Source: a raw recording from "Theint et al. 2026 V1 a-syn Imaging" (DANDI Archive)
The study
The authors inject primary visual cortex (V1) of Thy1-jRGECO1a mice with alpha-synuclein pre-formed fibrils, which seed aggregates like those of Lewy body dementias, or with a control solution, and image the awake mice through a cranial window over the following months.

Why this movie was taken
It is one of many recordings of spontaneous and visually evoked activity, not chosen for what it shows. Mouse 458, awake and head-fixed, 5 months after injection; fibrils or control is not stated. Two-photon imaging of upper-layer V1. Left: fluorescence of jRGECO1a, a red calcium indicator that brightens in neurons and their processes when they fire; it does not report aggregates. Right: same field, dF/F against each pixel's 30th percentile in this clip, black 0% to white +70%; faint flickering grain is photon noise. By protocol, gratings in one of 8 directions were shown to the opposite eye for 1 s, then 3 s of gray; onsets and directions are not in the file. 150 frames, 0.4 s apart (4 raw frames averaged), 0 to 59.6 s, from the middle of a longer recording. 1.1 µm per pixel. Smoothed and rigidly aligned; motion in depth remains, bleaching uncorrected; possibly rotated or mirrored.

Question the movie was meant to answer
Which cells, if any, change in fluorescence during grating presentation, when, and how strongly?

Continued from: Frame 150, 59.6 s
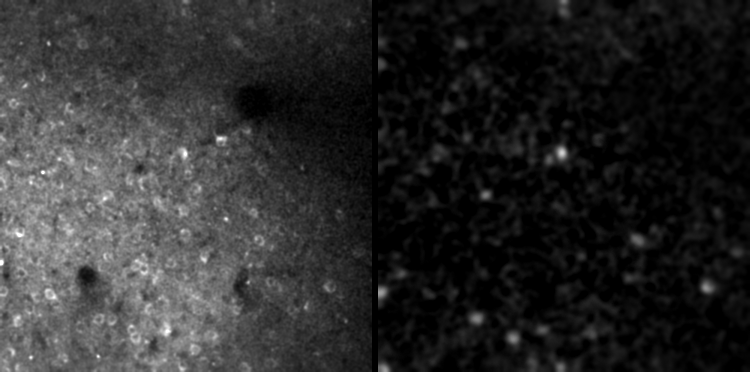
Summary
Upper-layer V1 neurons answer the gratings sparsely and on schedule. Every 4 s, at about 0.4 s past each multiple of 4 s, a different small set of somata brightens, from two or three cells (20.4, 52.4 s) to about fifteen (4.4, 44.4 s), often with a neuropil rise. The sets return after 32 s, the time eight directions take: 0.4 and 32.4 s, 4.4 and 36.4 s, 12.4 and 44.4 s, 16.4 and 48.4 s, 24.4 and 56.4 s. Directionally tuned firing explains this best.

The neuropil then often sinks about 10% below its usual level 1 to 2 s into the cycle (13.6, 21.6, 29.2, 37.6 s). Between responses other neurons burst in the gray, and broader events at 17.2 and 27.2 s do not fit the grating rhythm. Calcium clears from this sensor fast enough (half-decay 0.1 to 0.2 s in these mouse lines, PMC6181368) for such rises and falls within one frame. Resting rings, vessels and bright puncta hold steady through them, so tissue movement or light changes probably contribute little.

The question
Largely yes. Of about 270 active somata, some 50 follow the 4 s cycle: about 35 peak in the response window and about 20 in the gray. The same test finds none in a spontaneous recording from this mouse. Responses start near each multiple of 4 s, peak at about 0.4 s and are mostly over by 1.2 to 1.6 s. The strongest reach the top of the display, about +70% or more (12.4, 28.4, 36.4, 44.4, 56.0 s); many are 20 to 40%. Response patterns 32 s apart correlate at about 0.5, against about 0.2 or less at other spacings. Onsets are inferred from this rhythm, and which direction each slot showed is unknown. Treatment is unstated, so no fibril effect can be inferred.

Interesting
1. Several neurons burst only in the gray and fall silent at each response, such as the one above the round vessel and the corner cell. Gratings probably suppress them, by inhibition, or they prefer uniform gray. The timing is secure and the cause a guess. Logged onsets with varied contrast, and recordings of inhibitory neurons, would test it.

2. Responding sets also tend to resemble each other 12 and 20 s apart, as at 16.4, 28.4 and 48.4 s. Opposite directions of one orientation may be spaced that way in the sequence. Confidence is moderate with under two full cycles; the stimulus log would settle it.

3. Several tiny, very bright puncta persist throughout, one at the neuron above the elongated vessel. jRGECO1a is known to accumulate in lysosomes in these lines (PMC6181368), but lipofuscin or dendrites cut across are possible. Persistence is clear, identity a guess. Emission spectra and lysosomal staining would separate these.

